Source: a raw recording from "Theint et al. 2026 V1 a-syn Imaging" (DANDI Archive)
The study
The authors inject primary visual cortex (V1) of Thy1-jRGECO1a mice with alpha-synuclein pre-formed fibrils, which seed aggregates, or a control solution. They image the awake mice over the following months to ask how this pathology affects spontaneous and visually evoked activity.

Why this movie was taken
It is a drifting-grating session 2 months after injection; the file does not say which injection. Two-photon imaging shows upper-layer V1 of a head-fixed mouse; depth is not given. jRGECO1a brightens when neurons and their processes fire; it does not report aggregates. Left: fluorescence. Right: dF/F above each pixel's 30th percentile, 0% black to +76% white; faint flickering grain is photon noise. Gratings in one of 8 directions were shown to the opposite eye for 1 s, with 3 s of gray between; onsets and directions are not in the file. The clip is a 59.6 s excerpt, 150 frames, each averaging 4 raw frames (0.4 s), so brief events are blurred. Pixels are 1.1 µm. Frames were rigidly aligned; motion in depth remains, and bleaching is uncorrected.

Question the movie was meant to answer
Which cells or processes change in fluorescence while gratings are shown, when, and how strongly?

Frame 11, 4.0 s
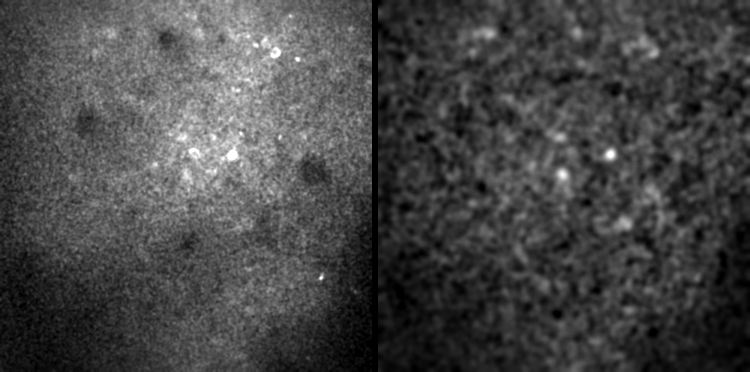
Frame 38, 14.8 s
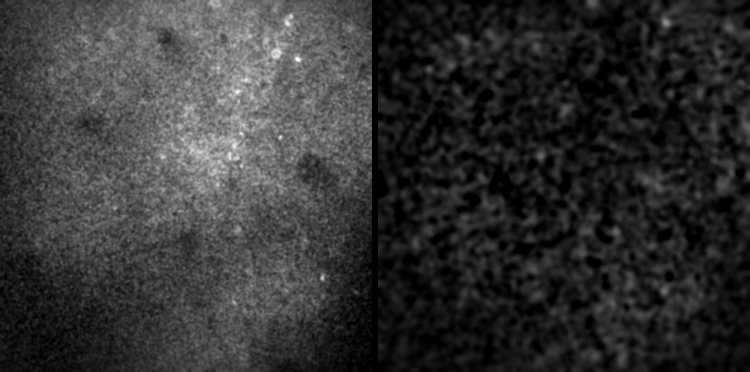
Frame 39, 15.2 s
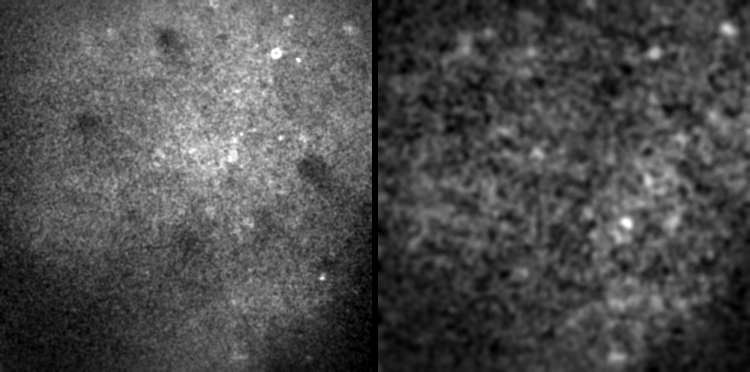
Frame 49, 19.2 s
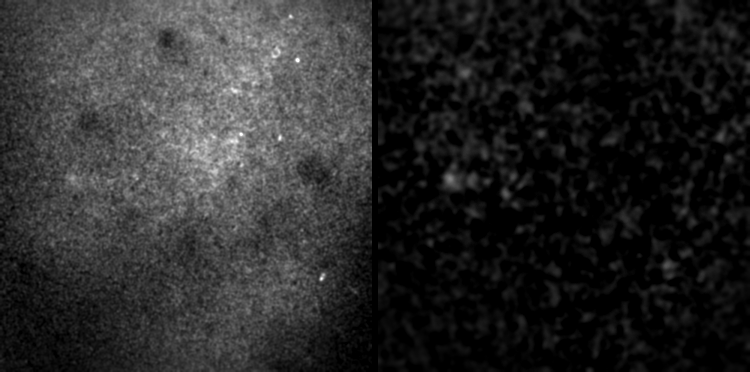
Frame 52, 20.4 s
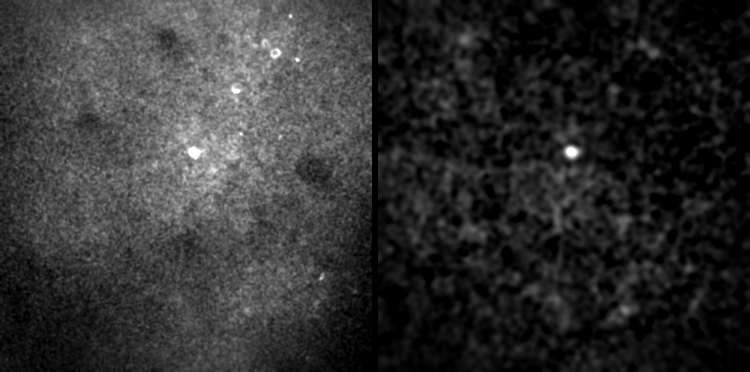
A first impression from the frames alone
The most reliable neuron waxes and wanes about every four cycles (16 s), which could be orientation tuning. The kymograph shows graded bursts, not a uniformly responsive cell. Its low points fall near 4 s (silent), 20 s (about 25%), 36 s (delayed and shorter than its neighbours) and 52 s (about 50% for one frame), each 16 s apart. Long, strong bursts fall near 12, 28 and 44 s, halfway between. If directions stepped by 45 degrees in order, four cycles would be 180 degrees, so a direction-insensitive, orientation-tuned cell would show this period. The summary guessed broad tuning; this reading is more specific. A slow gain change overlaps it: bursts near 32, 40 and 56 s are also strong, and the next expected peak at 60 s lies beyond the clip. The ordered sweep is a guess.

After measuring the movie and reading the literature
A neuron's responses hint at repeating grating order
One visual cortex neuron answers most moving-stripe stimuli with a strength that rises and falls every four stimuli, and in this movie about a quarter of the other measured sites repeat their own pattern every eight, which suggests the eight directions came in a fixed repeating order, though the order itself could not be checked.

What could not be tested comes first: directions, behaviour and the rest of the recording are unavailable, so orientation tuning and sweep order are inferences from under two sweeps.

The neuron is real, and its waxing and waning is mostly as described. Its soma is clipped at its brightest, so I rebuilt its amplitude from unclipped pixels. Three of the four claimed lows (4, 20, 52 s) are the three weakest of 15 responses, and all three claimed highs are strong. The fourth low, at 36 s, fails. A four-cycle rhythm explains two thirds of the detrended variance, but after competing with other periods p is only 0.023 to 0.075 across variants.

One cell picked by eye cannot establish tuning, so I left it out. In this movie, 14 of 59 other sites repeat an eight-slot pattern (joint p<0.001) and 12 of 59 carry a four-cycle rhythm (p = 0.0025). All 7 available pairs of cycles eight apart resemble each other. The effect is tied to the evoked window and mostly gone in gray. Sites prefer different slots, though many share this neuron's.

Review turned up a confound. Residual vertical motion, about a quarter pixel, follows the same four-cycle rhythm, and one of three static bright spots does too. Regressing out motion, focus and neuropil leaves the neuron's rhythm (p = 0.020) and the population repeat intact. A stimulus-linked change in behaviour could still contribute.

Elsewhere, 1 of 2 other grating movies repeats every eight cycles and neither shows a significant four-cycle component. One of 3 black-screen movies is borderline positive for the eight-cycle repeat (p = 0.046), a warning about small effects. Averaging was identical in every movie and should not create the rhythm here alone; the short excerpt can flatter it.

What is seen is a repeating, stimulus-locked, site-specific pattern in this movie. A fixed eight-stimulus order is the likely cause. That stimuli four apart share an orientation is less certain: the neuron's slot means rise and fall twice per sequence with near-equal responses to putative opposite directions, and the four-cycle share is enriched in repeating sites (p = 0.022). Against it, the 2.67-cycle harmonic repeats equally well, the eight-cycle one does not, and lag-4 similarity is not significant. A scrambled fixed order remains possible.

If the reading is right, the cell is ordinary: tuned cells in Thy1-jRGECO1a visual cortex are published (PMC6181368), as is weak direction selectivity in superficial layers (PMC7092962). The source preprint could not be opened, the injection is unknown, and nothing here bears on synuclein.

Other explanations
1. Fixed but scrambled order (about 0.2). For: strong 2.67-cycle and no eight-cycle harmonic. Against: four-cycle enrichment (12 of 59 sites).

2. Chance; cell and period picked after viewing (about 0.07). For: A alone reaches only 0.023 to 0.075 after period competition. Against: 12 and 14 of 59 other sites.

3. Shared state: arousal, running or startle, perhaps itself stimulus-driven (about 0.06). For: vertical image shift has the same rhythm, r = 0.54 with A; A correlates 0.50 with local neuropil (0.15 with the mean); 11 of 24 strong sites share A's phase; a slow gain rise at 24 to 46 s. Against: rhythm survives regression, other sites peak in other slots, common signal was removed. No behaviour trace to test it.

4. Motion, clipping, averaging or excerpting (about 0.02). One of three bright static spots also shows a four-cycle term (R2 0.53, p = 0.02), one is p = 0.12, one p = 0.42, so slight motion leakage exists. Clipping was bypassed. Rigid alignment leaves 0.24 px SD. Four-frame averaging gives exactly 10 bins per 4 s and was the same in all movies, so it should not create a 16 or 32 s rhythm only here. The excerpt can make a short rhythm look regular: under two sweeps.

5. Only four orientations shown. Lag 8 exceeds lag 4 (0.31 versus -0.04), against it.

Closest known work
Nearest: PMC6181368 (opened at matching passages). Thy1-jRGECO1a mice, two-photon layer 2/3 V1, gratings in 8 directions, tuned cells and orientation index reported. Same kind of cell and indicator; differs in anesthesia, known directions, no synuclein. Left as new: no biology; only the inference that this recording's stimulus order repeats every eight.

PMC7092962 (opened at matching passages): superficial mouse V1 cells have higher orientation and lower direction selectivity than deeper ones, matching A's inferred profile; stimuli known.

PMC9981605 (opened at matching passages): predictably rotating gratings in mouse V1, 30-degree steps at 4 Hz, give oscillating profiles; order known.

PMC8643497 (opened, search for gratings found nothing): synuclein seeding and cortical imaging.

PMC11733020 (not opened, abstract opening only): synuclein and motor cortex excitability.

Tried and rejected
- Plain circular ROI trace: saturation compresses A's peaks; replaced by a fit ignoring clipped pixels.
- Frame-by-frame population autocorrelation: subtracting the 4 s mean makes artificial dips at multiples of 4 s, so not relied on.
- Slot-pair similarity as proof of order: p = 0.09.
- Plain lag-8 test: mild positives in two of three spontaneous movies (p 0.012 to 0.036). The lag-8 minus lag-7/9 contrast still leaves one at p = 0.046.
- Offset scan of that contrast: spontaneous movies reach z 2.1 at their best offset, so small z values mean little; the main movie reaches 4.7.
- Per-site tests against independent nulls: one spontaneous movie gave up to 8 of 60 sites, so I used a joint permutation.
- Four-cycle test in other grating movies: not significant, though 4 s stimulus locking is visible there (31 and 16 of 60 sites; spontaneous 1, 0, 2). In rec_16236136 the 2.67-cycle (p = 0.007) and eight-cycle (p = 0.038) harmonics do better than the four-cycle one.

